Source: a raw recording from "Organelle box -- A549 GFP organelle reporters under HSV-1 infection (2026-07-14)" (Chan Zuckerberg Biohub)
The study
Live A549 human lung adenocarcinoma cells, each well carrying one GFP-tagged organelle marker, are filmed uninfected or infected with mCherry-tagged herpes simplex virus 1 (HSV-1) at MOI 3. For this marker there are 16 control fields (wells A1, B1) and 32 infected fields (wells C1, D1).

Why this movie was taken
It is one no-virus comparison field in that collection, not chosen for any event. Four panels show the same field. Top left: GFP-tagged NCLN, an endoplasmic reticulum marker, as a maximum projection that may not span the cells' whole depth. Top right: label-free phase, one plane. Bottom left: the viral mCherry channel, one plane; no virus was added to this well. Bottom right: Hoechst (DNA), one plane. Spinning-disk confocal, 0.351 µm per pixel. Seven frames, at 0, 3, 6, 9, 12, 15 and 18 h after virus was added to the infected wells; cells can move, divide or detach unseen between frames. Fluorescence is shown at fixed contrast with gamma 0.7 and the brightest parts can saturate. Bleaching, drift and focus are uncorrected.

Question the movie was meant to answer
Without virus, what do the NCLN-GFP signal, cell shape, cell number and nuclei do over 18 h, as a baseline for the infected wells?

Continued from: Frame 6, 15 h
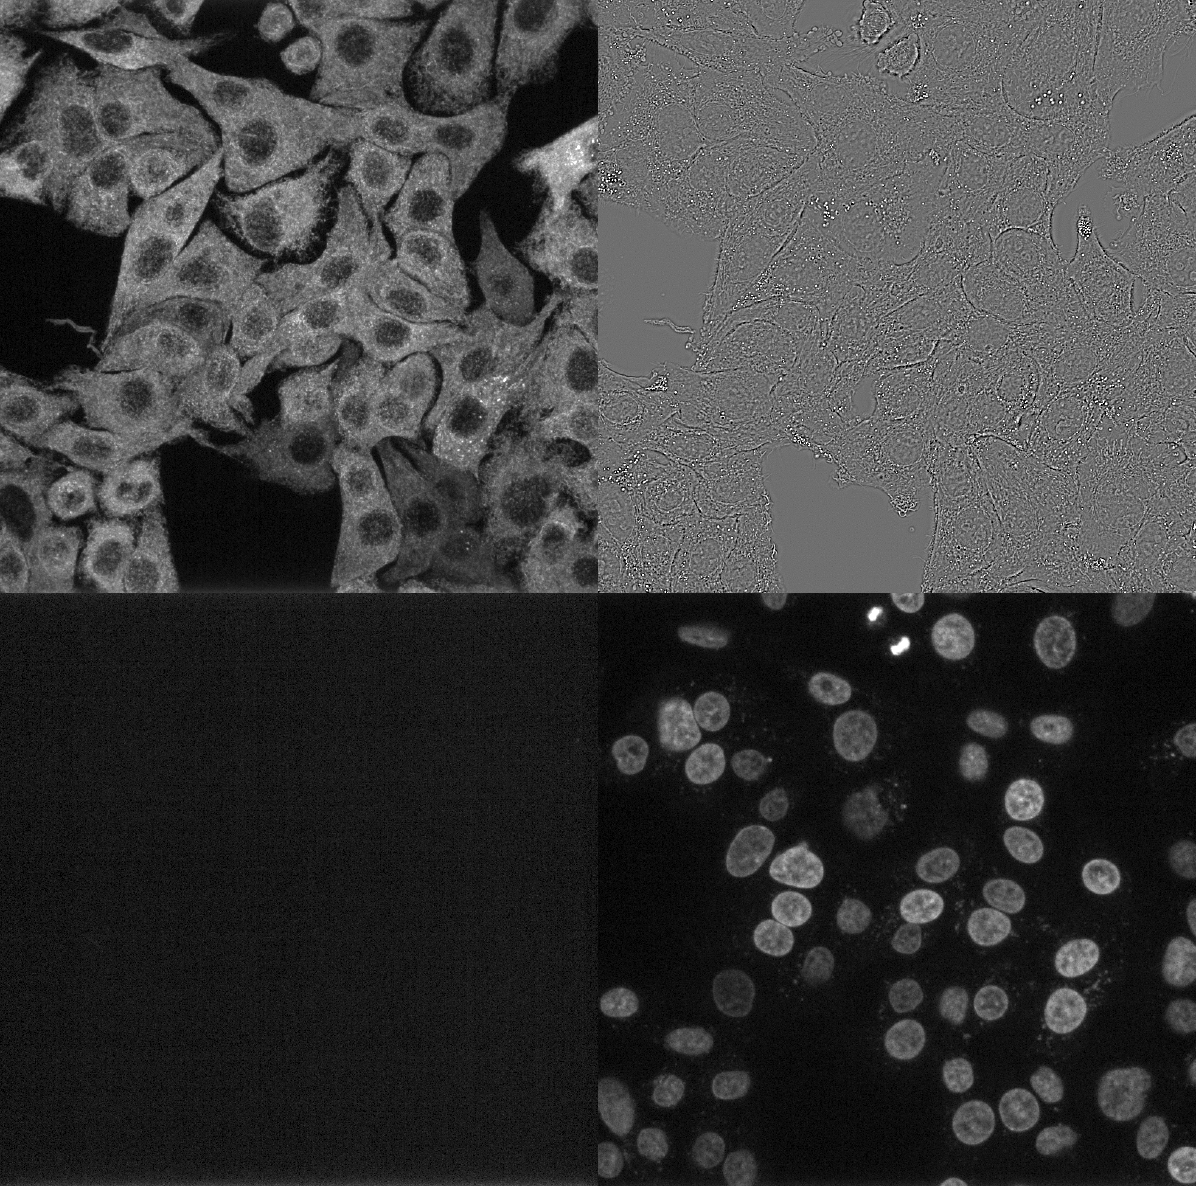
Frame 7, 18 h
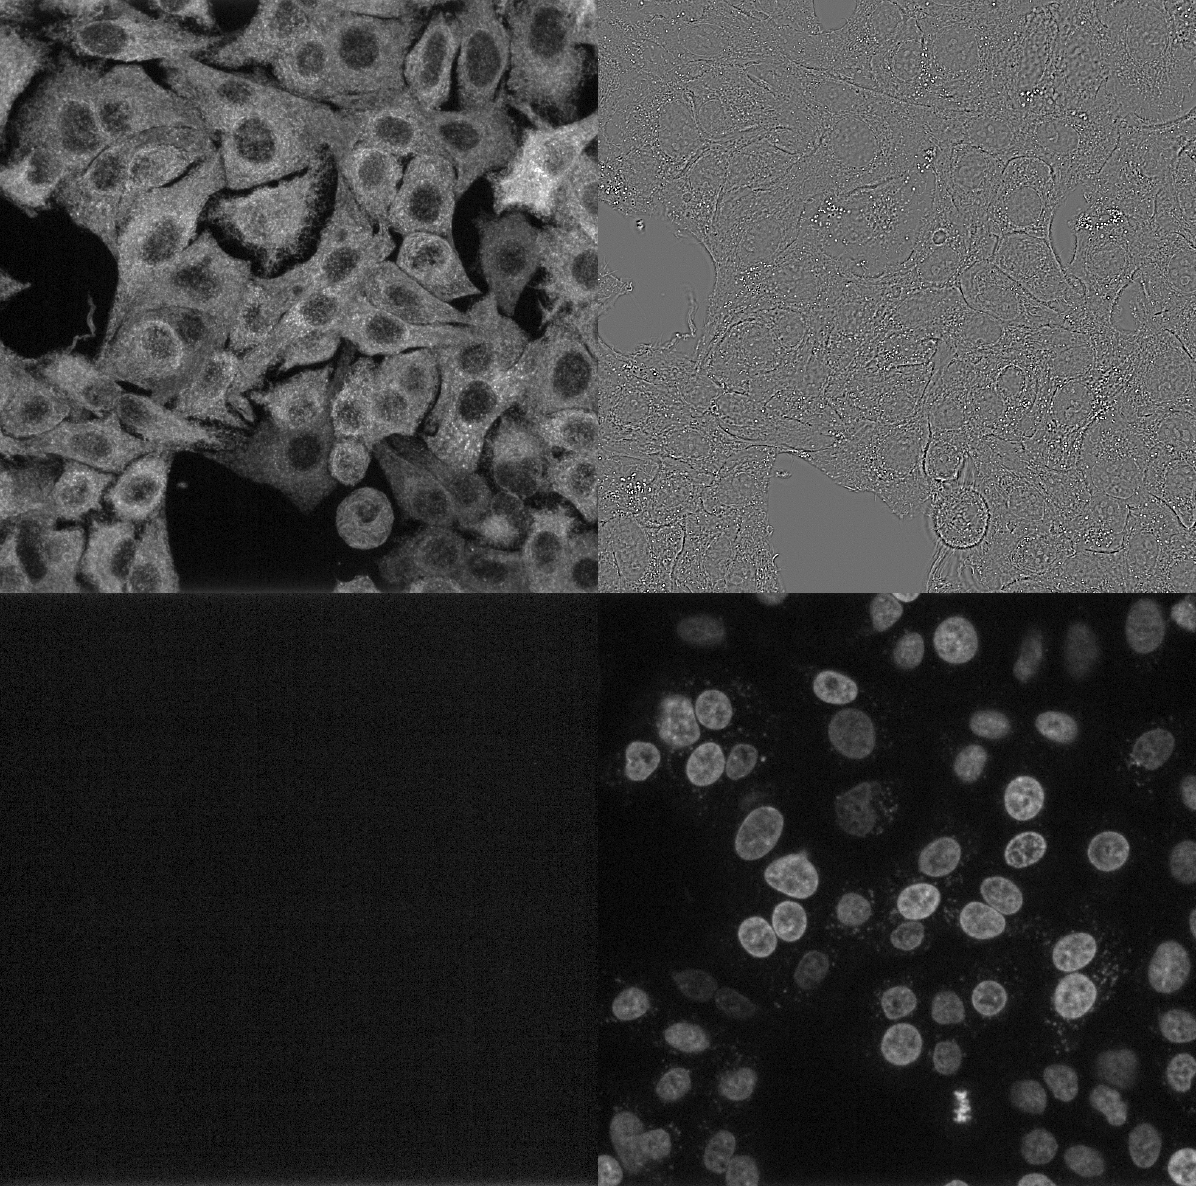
The uninfected culture is still proliferating at 18 h. At the lower gap, the interphase cell that carried a large nucleus at 15 h has rounded up around a bright, ragged chromosome plate, probably late prometaphase or metaphase. NCLN fills it except for a dark pocket around the chromosomes. The top-edge telophase pair now has oval, decondensed nuclei in flattened cells. Two smaller nuclei have replaced one large nucleus both at the left and in the upper right, and the lower-right island has gained small nuclei in place of a large one: probably divisions missed between frames.

The NCLN-bright cell has advanced from the right border and, with its spreading neighbours, closed most of the upper-right opening; the dim cell beside it has broadened. In the fringed cell, the ER-poor margin has widened and NCLN now covers the nucleus. Its ER has probably withdrawn inward from a thin lamella, since phase shows no bare substrate.

As a baseline, nuclei have risen from about 48 to about 71, edge-cut ones included at both times, through division and some immigration, and cells cover about 90% of the field. Most interphase cells keep spread shapes, smooth nuclei and cytoplasm-wide NCLN; mCherry stays at background. Rounding and bright condensed DNA therefore occur here without virus.

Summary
These A549 cells grow, divide and spread, and their ER is rebuilt around daughter nuclei after each mitosis. At 0 h they formed loose islands of about 48 nuclei, with NCLN throughout the cytoplasm and most nuclei smooth and in interphase. A metaphase plate and a probable ending division appeared at 3 h. The bright chromatin had gone by 6 h, when NCLN again surrounded interphase nuclei at those sites. Small daughter pairs appeared at 9 h, and two metaphase plates and a probable telophase pair at 12 h. By 15 h these had given way to interphase nuclei, while a new late-telophase pair appeared. At 18 h another cell was in prometaphase or metaphase, its NCLN excluded from the chromosomes.

Daughters flattened, neighbours spread and an NCLN-bright cell moved in from the right border, so coverage rose from about 60% to 90% of the field by 18 h, when there were about 71 nuclei. An isolated rounded cell re-spread by 9 h, so rounding was reversible. Coarse NCLN puncta became fewer early but persisted in a few cells.

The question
The movie answers this partly: clearly for cell shape, approximate number and nuclei, less so for NCLN intensity. Without virus, nuclei rose about 1.5-fold from 0 to 18 h, although migration across the borders prevents an exact division rate. Interphase cells stayed spread, with mostly oval, textured nuclei; rounding and condensed DNA were mainly mitotic and brief (3, 12, 15, 18 h). NCLN kept its cytoplasm-wide, nucleus-sparing pattern in nearly all interphase cells, but its cytoplasmic signal fell about 17% by 3 h and 30% by 18 h, which bleaching, focus or turnover could explain. Typical Hoechst brightness fell by about a third too, so dimming alone does not indicate infection. mCherry stayed at background. Two other control fields rose about 1.5- and 1.7-fold in nuclei and dimmed by about a fifth in NCLN; three of 16 fields still give only a rough idea of variability. Infected wells should therefore be judged on sustained, widespread change: in one infected field, many cells were rounded, with small, rim-stained nuclei and rising mCherry, by 12 h.

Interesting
1. The spiky cell with a multilobed nucleus at 0 h appears to be the later fringed cell. It did not visibly divide. ER strands stopped short of a thin, ER-poor margin from the start; that margin widened by 18 h while the nucleus grew dim in Hoechst and NCLN came to cover it. It may be a polyploid or arrested cell after faulty mitosis. I am fairly sure of its identity, less so of the cause. Faster imaging with a lamin marker, membrane dye and p21 staining would test this.

2. Small Hoechst puncta lie outside many nuclei, already at 0 h and prominent beside some at 18 h. They could be mitochondrial DNA, dye in lysosomes or mycoplasma. I am confident they exist, not what they are. TFAM and LAMP1 co-staining and mycoplasma PCR would separate these.

3. Coarse NCLN puncta crowded two cells at 0 h, then mostly faded by 6 h, with some in a few cells later. They might be lysosomal turnover of tagged protein or autofluorescence. Confidence in the cause is low; untagged cells, LAMP1 co-labelling and lysosomal inhibition would help.

